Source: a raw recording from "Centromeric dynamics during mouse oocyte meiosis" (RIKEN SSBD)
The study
Confocal time-lapses of mouse oocytes in meiosis, collected to follow SUMO, PIAS ligases, Sgo2 and PP2A at centromeres, and centromeric cohesion.

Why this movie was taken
It is one of several recordings of oocytes expressing tagged SUMO1, SUMO2 or SUMO3 in the conjugatable (gg) form; here SUMO2, going by the folder name. No drug or other treatment is recorded. Left panel: fluorescence, a maximum projection of 10 planes 2.7 µm apart; green is tagged SUMO2 ("NG" may mean mNeonGreen, not confirmed), magenta is probably H2B-mCherry (chromosomes), not named for this set. Right panel: transmitted light, middle plane only. Field 30 µm, 0.085 µm per pixel. 62 frames about 10 min apart, 0 to 611.2 min; 32 are missing and black, so events may fall in gaps. The stage at the first frame is not recorded. Whole-field jumps are probably microscope re-centring. Images are smoothed, gamma 0.8, with one fixed contrast per channel for this movie; a weak channel may show mostly background, and bleaching is uncorrected. Projection hides depth.

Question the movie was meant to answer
Where is tagged SUMO2 in the oocyte relative to the chromosomes, and does its distribution or intensity change over the recording?

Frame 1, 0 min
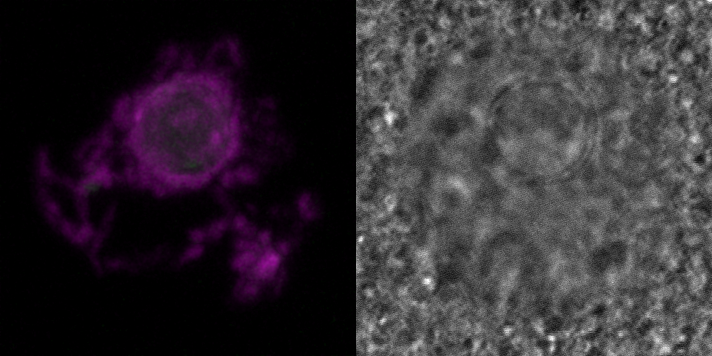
This fully grown mouse oocyte is probably just leaving prophase I arrest, its germinal vesicle (nucleus) still recognisable but perhaps already leaky. In transmitted light, smooth nucleoplasm still stands apart from the granular cytoplasm and holds a round nucleolus roughly 9 µm across. Chromatin, probably marked by H2B-mCherry, wraps this nucleolus in a nearly complete shell and spreads outward as strands and clumps; no separate bivalents are visible. Such a shell is known from oocytes that have largely silenced transcription and are competent to resume meiosis.

On resumption, CDK1 activation normally breaks down the nuclear envelope, bivalents condense and a spindle aligns them. Separase then cleaves arm cohesin, while Sgo2–PP2A protects centromeric cohesin until meiosis II. Tagged, conjugatable SUMO2 reports where this modifier gathers, although fluorescence alone cannot separate conjugated from free SUMO2.

SUMO2 fills the nucleolus evenly and marks two outlying chromatin patches, but the nucleoplasm between them is dark. In sister oocytes of this dataset with an intact nucleus, tagged SUMO2 fills the nucleoplasm. Its absence here therefore suggests that the mobile pool has already escaped, leaving what is bound to nucleolus and chromatin. The mouse nuclear envelope becomes permeable before it visibly breaks down (PMC11503394). Low expression is the alternative. Without a centromere marker, the patches cannot be called centromeric.

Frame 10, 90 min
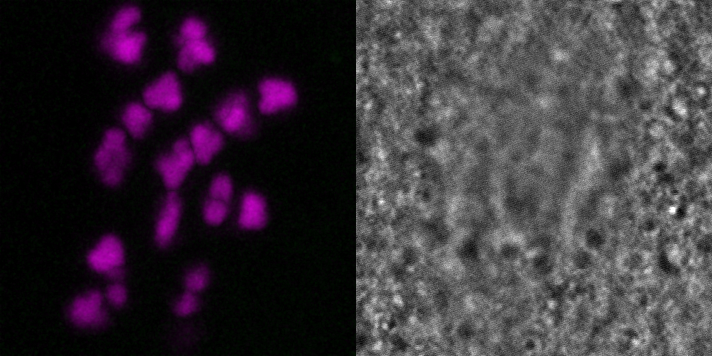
The oocyte has resumed meiosis and entered prometaphase I. Within the first 30 minutes the nucleolus disappeared and the nuclear outline was lost, so the germinal vesicle has very probably broken down, as CDK1 activity would drive. Chromatin from the perinucleolar shell and strands compacted into a crowded cluster, and by 60 to 90 minutes this had loosened into separate, stubby, lobed bodies that are probably bivalents. Condensin-driven compaction likely explains the denser H2B signal.

The bivalents now lie scattered through an elongated granule-poor area and are not aligned. In other mouse oocytes, growing microtubule arrays and motors push chromosomes outward before they congress; faint streaks here could be spindle fibres, but microtubules are unlabelled.

SUMO2 leaves the chromatin in steps. At 30 minutes it still coats the condensing chromosomes weakly and forms one compact focus among them; the coat fades to near background by 60 to 90 minutes. The focus is brightest at 40 minutes, lies clear of the chromosomes by 50 to 60 minutes, and is only a trace at 90 minutes. A single body that drifts off chromatin is unlikely to be centromeric and may be a nucleolar remnant. Meanwhile a very faint cytoplasmic SUMO2 haze begins to rise, from dispersal of nuclear SUMO2, new synthesis or both.

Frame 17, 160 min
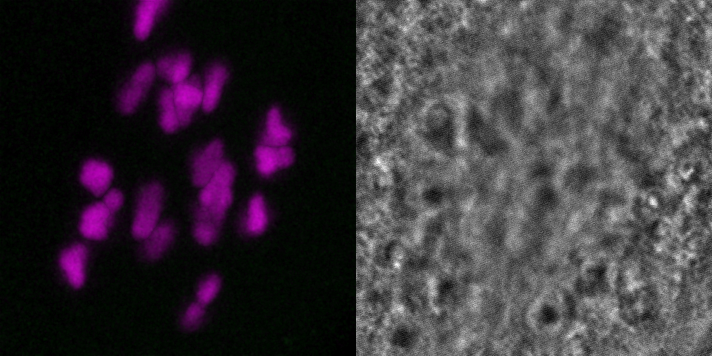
The oocyte is still in prometaphase I, but its bivalents are now coming under directional tension, probably because the microtubules are organising into a bipolar spindle. Several bivalents have lengthened into rods with roughly parallel long axes. This was already starting in the central group at 100 minutes and includes more of them by 160 minutes. In mouse oocytes, homologous kinetochores pulled toward opposite poles stretch a bivalent along the spindle axis while chiasmata and arm cohesin hold it together. Here neither kinetochores nor microtubules are labelled, so biorientation is an inference.

Congression is incomplete: the bivalents remain spread along the granule-poor area, some stubby or crowded together, with no metaphase plate. Such slow alignment fits the hours-long prometaphase and repeated correction of kinetochore attachments known in these oocytes. No homologue separation is evident.

SUMO2 still shows no focus on the bivalents or at their tips, where mouse centromeres lie, so chromosome stretching has not brought a detectable centromeric pool.

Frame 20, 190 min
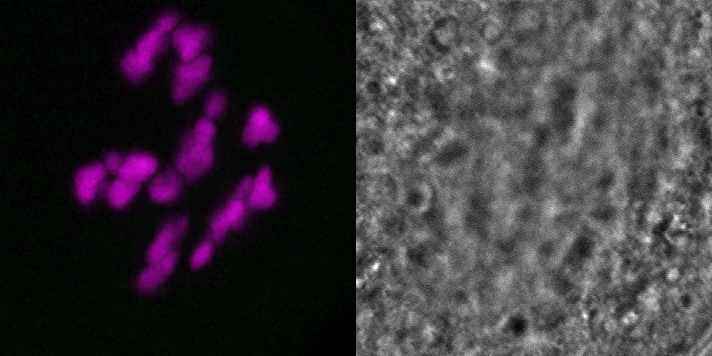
The oocyte remains in prometaphase I, with its bivalents still repositioning rather than settling on a plate. Over these 30 minutes the groups have been reshuffled: the crowd at one end of the granule-poor area has opened out, while stubby bivalents still cluster at one side. The set now spans slightly less of that area's length, which could be early congression. However, projection, spindle tilt or bivalents outside the field could also explain it.

Many rods still share roughly the same oblique axis, supporting sustained tension along a common spindle axis. The rounder and three-lobed bodies may be bivalents seen partly end-on, or ones not yet under balanced tension. Such mixed states fit ongoing correction of kinetochore attachments, probably through Aurora kinase activity as in other mouse oocytes. No homologue separation is evident, so arm cohesion probably still holds.

SUMO2 remains undetectable above background on the bivalents, including their tips.

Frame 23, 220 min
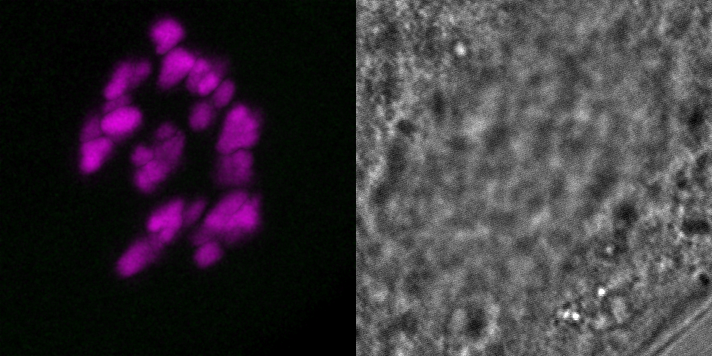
The bivalents are still in prometaphase I, but they have moved into an open loop around a chromosome-poor centre. At 200 minutes one end of the set formed an arc; by 220 minutes bivalents extended along both sides, with one dim, lobed group left inside. In other mouse oocytes, chromosomes collect on the outside of the forming spindle as a "prometaphase belt" before biorienting. This loop may be such a belt seen obliquely, but microtubules are unlabelled and projection could create the gap. Many bivalents still lie along the shared oblique axis, suggesting continuing tension, and there is no plate or clear homologue separation.

The oocyte's edge now lies slightly nearer the chromosomes, too small a change to call spindle migration.

SUMO2 shows no focus on the bivalents. Its channel's very faint haze seems to fade toward the oocyte's edge, consistent with dispersed cytoplasmic SUMO2, though autofluorescence could look the same.

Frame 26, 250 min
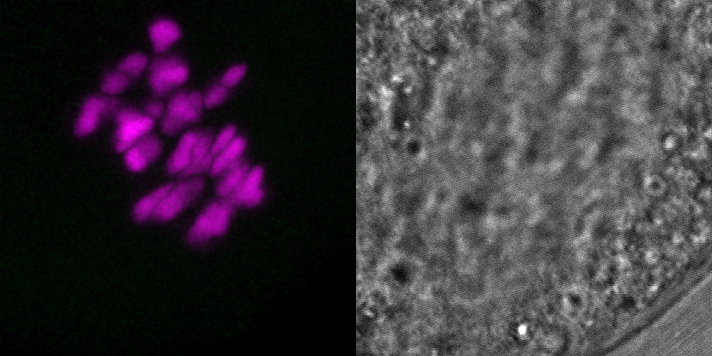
The oocyte is now in late prometaphase I, and its bivalents are congressing toward a common plane. By 230 minutes bivalents had filled the previously empty centre of the loop. By 250 minutes the set formed a broad, uneven band running roughly across the oblique axis shared by its rods. That geometry is expected when homologous kinetochores pull toward opposite poles and bivalents gather near the spindle equator, so it strengthens the case for a bipolar spindle. A prometaphase belt rotating in projection could also have closed the loop, but would not by itself explain the more uniform rod alignment.

Congression remains incomplete: a compact bivalent sits apart at one end, and several are staggered along the rod axis. Paired lobes within rods could be homologues still held together by chiasmata; there is no coordinated separation to suggest anaphase. Movement toward the cortex is not clear.

SUMO2 still forms no detectable focus on the bivalents, despite their better alignment.

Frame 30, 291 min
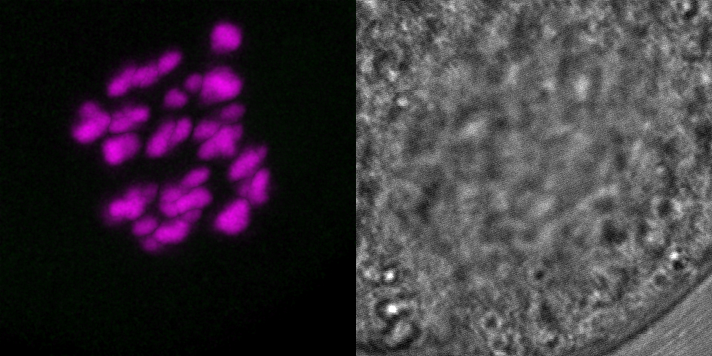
The oocyte is still in prometaphase I, and its bivalents have not held the alignment they were approaching. By 261 minutes the band was more compact, with rods stacked side by side. By 271 minutes it was loosening, and at 291 minutes the bivalents were spread wide, with a chromosome-poor gap between two groups. The spindle may have tilted, so that the belt or forming plate is seen more obliquely, or bivalents may have left the equator as unstable kinetochore attachments were corrected. Projection cannot separate these, so some of the congression I inferred at 250 minutes may have been viewing angle.

Many rods still share an axis, now turned slightly, consistent with continued bipolar tension and some spindle rotation. The gap lies closer to parallel with the rods than across them, and paired lobes remain together, so this does not look like anaphase. The small round bodies are probably bivalent ends or bivalents seen end-on.

SUMO2 still forms no detectable chromosomal focus.

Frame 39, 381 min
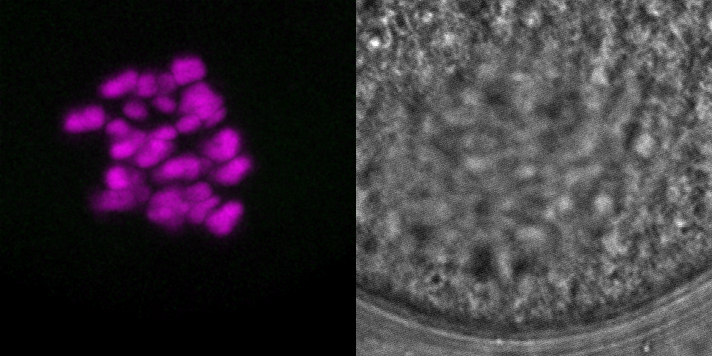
The oocyte is still in meiosis I, with its bivalents drawn back together but not yet on a tight metaphase plate. The gap between the two groups was already narrowing at 301 minutes and has filled by 381 minutes, strengthening the view that it was not homologue separation. The set has shortened mainly along the axis shared by its rods, from roughly 15 to 16 µm to 12 to 13 µm, while staying about 15 µm wide across it. That is the direction expected if bivalents are regathering toward the spindle equator, although tilt in projection could contribute. One two-lobed bivalent still lies out to the side, probably toward a pole.

Many bivalents keep a common orientation, and paired lobes remain together, consistent with bipolar tension resisted by arm cohesion. Roughly six hours after germinal vesicle breakdown, the absence of anaphase fits the long meiosis I of mouse oocytes, in which checkpoint signalling can restrain APC/C. The oocyte's edge has changed position, but the chromosomes are not clearly closer to it, so spindle migration is unproven.

SUMO2 still forms no detectable chromosomal focus.

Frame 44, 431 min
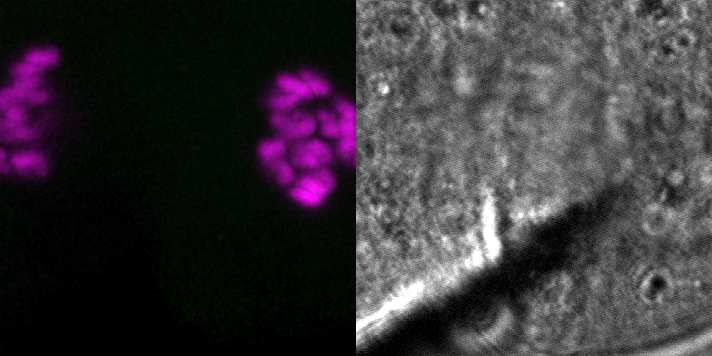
The oocyte has entered anaphase I, and its homologues have very probably separated. At 411 minutes the bivalents still formed one set, an open loop with many rods along a shared axis. By 431 minutes two chromosome groups lie about 25 µm apart along roughly that axis, with a chromosome-free zone between them. After hours in prometaphase, separation took 20 minutes or less. This suggests that APC/C activation released separase to cleave arm cohesin, followed by spindle elongation. Compact bodies within each group are probably dyads, still paired at centromeres protected by Sgo2–PP2A. Both groups are cut off by the field, so equal segregation cannot be checked.

The oocyte's smooth edge has become a sharp oblique boundary, with a bright fold pointing between the groups. This is probably an early cytokinetic furrow, though a cortical fold is possible; no polar body is clearly resolved.

SUMO2 shows no focus on either group or between them, so anaphase brought no detectable local accumulation.

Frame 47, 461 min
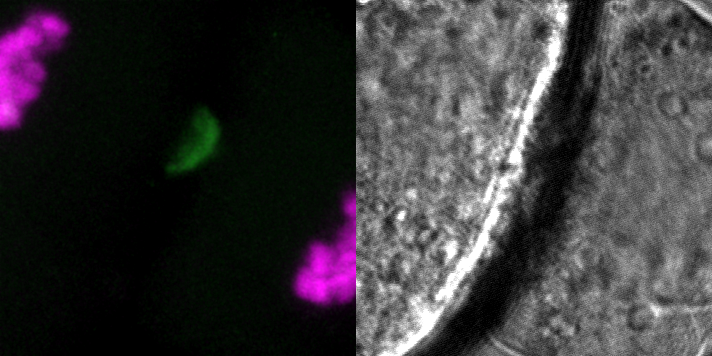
The oocyte is now in telophase I, and its SUMO2 has gathered in two places: at the division site and on the separated chromosomes. A continuous boundary separates two areas of cytoplasm, each holding one chromosome group, so the ingression suspected at 431 minutes was very probably the cytokinetic furrow. One side should be the first polar body, but the field is too small to tell which or compare sizes.

The brighter SUMO2 pool is a crescent about 6 µm long beside this boundary, between the groups and across their axis. That geometry fits the compacted central spindle or midbody, though microtubules are unlabelled. SUMO2-modified midzone proteins could be concentrating there, but which ones is unknown: immunostaining of mouse anaphase I oocytes put SUMO-2/3 on the chromosomes and not with Aurora B at the midzone (PMC11496499).

The chromosome groups have moved farther apart, with their facing edges now roughly 26 µm apart rather than 18, consistent with continued spindle elongation. Their dyads look more clumped, and SUMO2 now stands at nearly twice the surrounding cytoplasm on both groups, with one much brighter patch in the group on the more granular side. A diffuse coat plus a single patch does not look like one spot per centromere.

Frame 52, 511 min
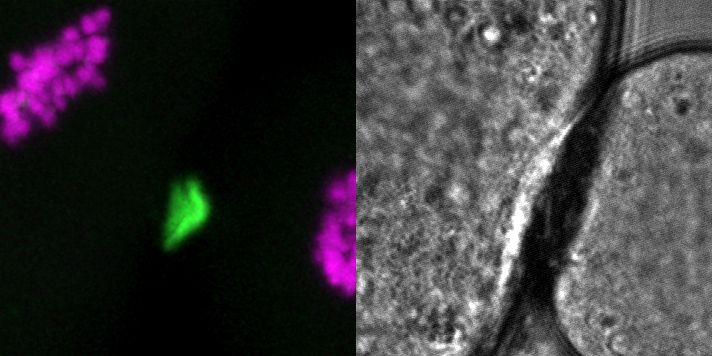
The dividing oocyte is completing its first polar body, and its SUMO2 pool keeps building at the division site while SUMO2 on the chromosomes wanes. The two cells have rounded away from each other, and clear space now opens at both ends of a shortened contact. The less granular cell, with the curved outline, is probably the polar body.

SUMO2 at the division site brightens about threefold from 461 to 501 minutes; after that its core saturates the display, so its peak cannot be read. It stays 6 to 7 µm long while thickening from about 3 to 4 µm, so recruitment probably contributes more than compaction. The crescent has become a fibrous wedge within the contact, as expected if SUMO2 coats bundled midzone microtubules maturing into a midbody; SUMO2-modified midzone proteins remain a guess.

The clumped dyads have loosened into distinct bodies, and one group forms a band across the division axis. In other mouse oocytes, CDK1 activity rises again without interphase, so this may be early meiosis II. The groups are not clearly separating further. SUMO2 still marks the granular cell's dyads as a patchy coat with one brighter focus, but its average excess over the cytoplasm has roughly halved since 481 minutes. The presumed polar body's dyads are barely above background.

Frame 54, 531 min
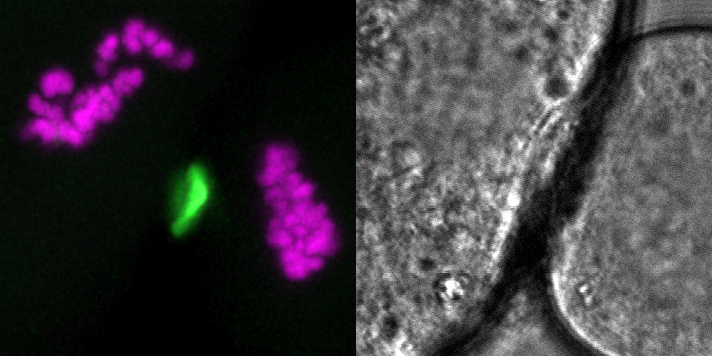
The oocyte appears to be passing from telophase I into early meiosis II, while its SUMO2 pool tightens at the division site. In the granular cell, probably the oocyte, the dyads have spread from a crowded band into a curved row, a dense cluster and one round body set apart. This dispersal suits a meiosis II spindle beginning to capture and reposition them. The presumed polar body's dyads remain one compact band. The groups' nearest edges are now roughly 10 µm apart rather than 21, so the anaphase spindle is probably no longer holding them apart. Both sets now lie mostly in view, but overlap prevents counting.

SUMO2 has condensed from a fibrous wedge into a bright, narrow arc about 6 µm long, bulging toward the presumed polar body with a fainter flank behind. Midzone material may be compacting into a midbody, although rotation toward edge-on would look similar.

On the oocyte's dyads the SUMO2 coat continues to fade as they disperse. One focus in the dense cluster is still clear, at over three times the cytoplasm, with weaker spots elsewhere; the polar body's dyads show none. So few foci among many dyads gives no support for a general centromeric pool.

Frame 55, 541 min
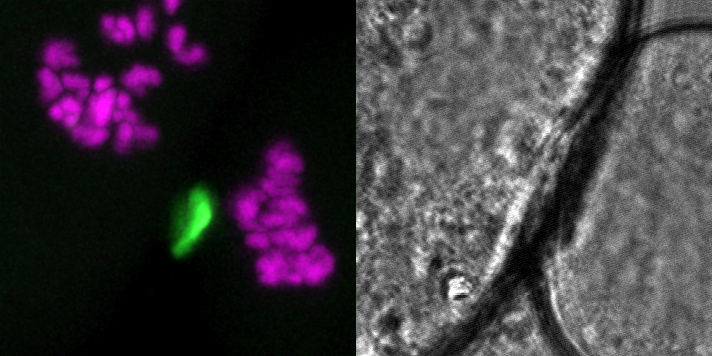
The oocyte's chromosomes are still dispersing, as expected if a meiosis II spindle is starting to organise them. In the granular cell, the dense cluster has opened into separate lobed bodies, and others have moved outward, one now reaching the field edge. Several are bent or V-shaped, which suits telocentric dyads whose arm cohesion was lost at anaphase I while their sisters stay joined near protected centromeres. Overlap of neighbouring dyads could look similar. There is no plate yet.

The presumed polar body's dyads have also loosened, and one side of their band now bulges to within about 1 to 2 µm of the SUMO2 arc, down from roughly 4 µm. This fits relaxation of the anaphase spindle, although tilt in projection could contribute.

SUMO2 remains a bright arc 6 to 7 µm long with its fainter flank, displaced slightly along the contact, so the probable midbody pool is holding steady rather than tightening further. On the oocyte's dyads SUMO2 is still fading overall, but the focus in the former dense cluster persists at about 1 µm across, so it is a lasting, local accumulation rather than a flicker.

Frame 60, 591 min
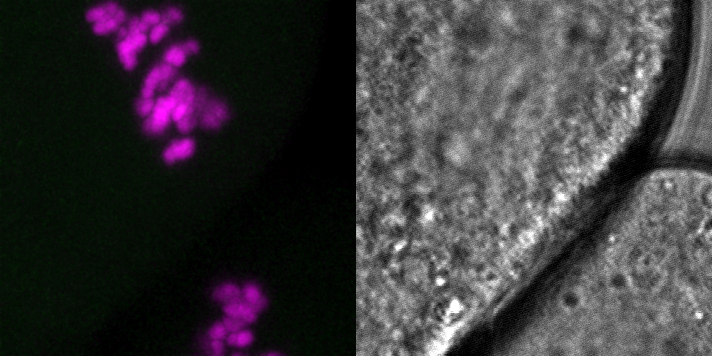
The oocyte is now gathering its dyads toward a meiosis II plate, and the SUMO2 pool at the division site is no longer detectable. At 551 minutes the dyads were widely scattered; by 591 minutes they form an uneven band reaching the field edge, with one body just off its inner end. This suggests congression on a meiosis II spindle. The band stands roughly perpendicular to the nearby cortex, so the unlabelled spindle probably lies along it, as is typical of mouse metaphase II. A smoother, faintly streaked cytoplasmic zone around the dyads fits this.

At 551 minutes SUMO2 was still bright, as two strips split by a narrow dark seam, possibly midzone material flanking a dense midbody core. It vanished during the unseen 40 minutes. Midbody disassembly or deSUMOylation could explain this, but the presumed polar body has shifted about 10 µm along the oocyte, so the midbody may have left the imaged volume.

On the dyads, SUMO2 was down to one small spot at 551 minutes and shows no clear focus at 591 minutes, completing the decline from telophase. The oocyte's diffuse cytoplasmic signal, by contrast, is now about a quarter higher than at 551 minutes, while the polar body's stays low.

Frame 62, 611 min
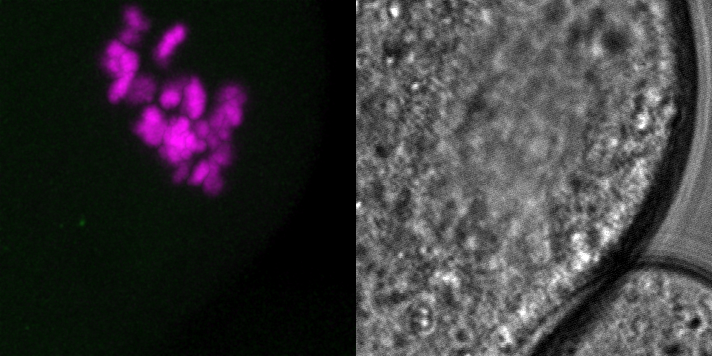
The oocyte remains in prometaphase II: its dyads have not tightened into a meiosis II plate. The uneven band has broadened by about 2 µm, with small gaps inside and one rod set apart. Several dyads still lie obliquely across the set's length, as expected under bipolar pulling, so they may be correcting attachments. Spindle rotation could also widen the set in projection, so the congression I inferred at 591 minutes may have been partly viewing angle. The smoother zone around the dyads persists, fitting a spindle that excludes granules. They remain about 6 to 7 µm from the cortex. The presumed polar body's dyads have left view as its contact shifted, probably through oocyte rotation or re-centring.

SUMO2 still forms no clear focus on the dyads. One tiny spot lies about 8 µm away in the cytoplasm, too slight to interpret. Across this recording, bound SUMO2 appeared at both ends of meiosis I: on nucleolus and chromatin as the nucleus broke down, then on the chromosomes and, far more strongly, at the division site in telophase. In between, only a slowly rising cytoplasmic haze was seen; centromeric SUMO2 remained unproven.

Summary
This oocyte resumed meiosis and completed one division. At 0 min, chromatin wrapped the nucleolus inside a still recognisable germinal vesicle, but SUMO2 was missing from the nucleoplasm, so the envelope was probably already leaky. The nucleolus and nuclear outline were lost by 30 min, and by 90 min chromatin had compacted into probable bivalents, as CDK1 and condensin would drive. Over about six hours these stretched along a shared axis, consistent with kinetochore pulling resisted by arm cohesion. They formed an open loop at 220 min and regrouped by 381 min, mainly by shortening along that axis, but no tight plate was seen.

Homologues very probably separated between 411 and 431 min, presumably by separase cleaving arm cohesin. By 461 min a furrow divided the cytoplasm, and tagged SUMO2 had gathered both between the chromosome groups and, more weakly, on them. The division-site pool brightened to at least 501 min, narrowed to an arc by 531 min, and was undetectable by 591 min; the chromosomal signal faded from 481 min. Without visibly re-forming a nucleus, the oocyte began regathering its dyads, which remained in probable prometaphase II at 611 min. Microtubules, kinetochores and cohesin were unlabelled, so these mechanisms are inferred.

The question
The movie answers this partly. Distribution and intensity clearly change. SUMO2 starts in the nucleolus and on chromatin patches (0 min), then weakly coats the condensing chromosomes beside one compact focus (30–40 min). The coat fades and the focus drifts off the chromosomes by 50–60 min. Through prometaphase I (220, 381 min) and at anaphase (431 min) there is no clear focus on chromosomes, only a slowly rising cytoplasmic haze. In telophase a strong pool forms between the chromosome groups (461–551 min). At the same time SUMO2 coats both groups at nearly twice the cytoplasm (461 min), with a brighter patch on the granular cell's dyads that persists, shrinking, to 551 min. Both are gone by 591 min. Sister SUMO2 oocytes and a SUMO3 oocyte also show a division-site pool and a telophase chromosomal signal.

Centromeric SUMO2 is not resolved. There is no centromere marker, and the telophase pattern is a patchy coat with few foci rather than one spot per dyad. A dim pool in metaphase could be lost in background, projection or the fixed contrast; immunostaining has placed SUMO-2/3 on mouse oocyte chromosomes in meiosis I and II (PMC11496499). Signal alone cannot distinguish conjugated from free SUMO2.

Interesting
1. SUMO2 gathers at the division site after homologue separation, being absent at 431 min and present at 461 min. This may mark SUMO2-modified midzone or midbody proteins. I am confident of the location, but not of the structure or conjugation. Compare gg with non-conjugatable SUMO2, label microtubules and candidate midzone proteins, and inhibit the SUMO E1 enzyme after anaphase onset.

2. SUMO2 returns to the chromosomes in telophase I and fades as the dyads loosen for meiosis II. It may accompany chromosome clumping while CDK1 activity is low, and reverse as CDK1 rises again. I am confident of the signal, not of its cause. Follow SUMO2 with a centromere marker and a CDK1 activity sensor, with and without a SUMO E1 inhibitor.

3. The SUMO2 pool disappears between 551 and 591 min. DeSUMOylation or midbody disassembly could explain this, but the contact also shifted, so I am unsure that it was truly lost. Image a larger volume without gaps, with a midbody marker and SENP protease inhibition or depletion.

4. The oocyte's dyads disperse by 531 min while the presumed polar body's remain a compact band, loosening only by 541 min. The two cytoplasms may differ in CDK1 activity or spindle assembly. Confidence is moderate to low, because the orientations differ in projection. Compare both cells in three dimensions with tubulin across many oocytes.

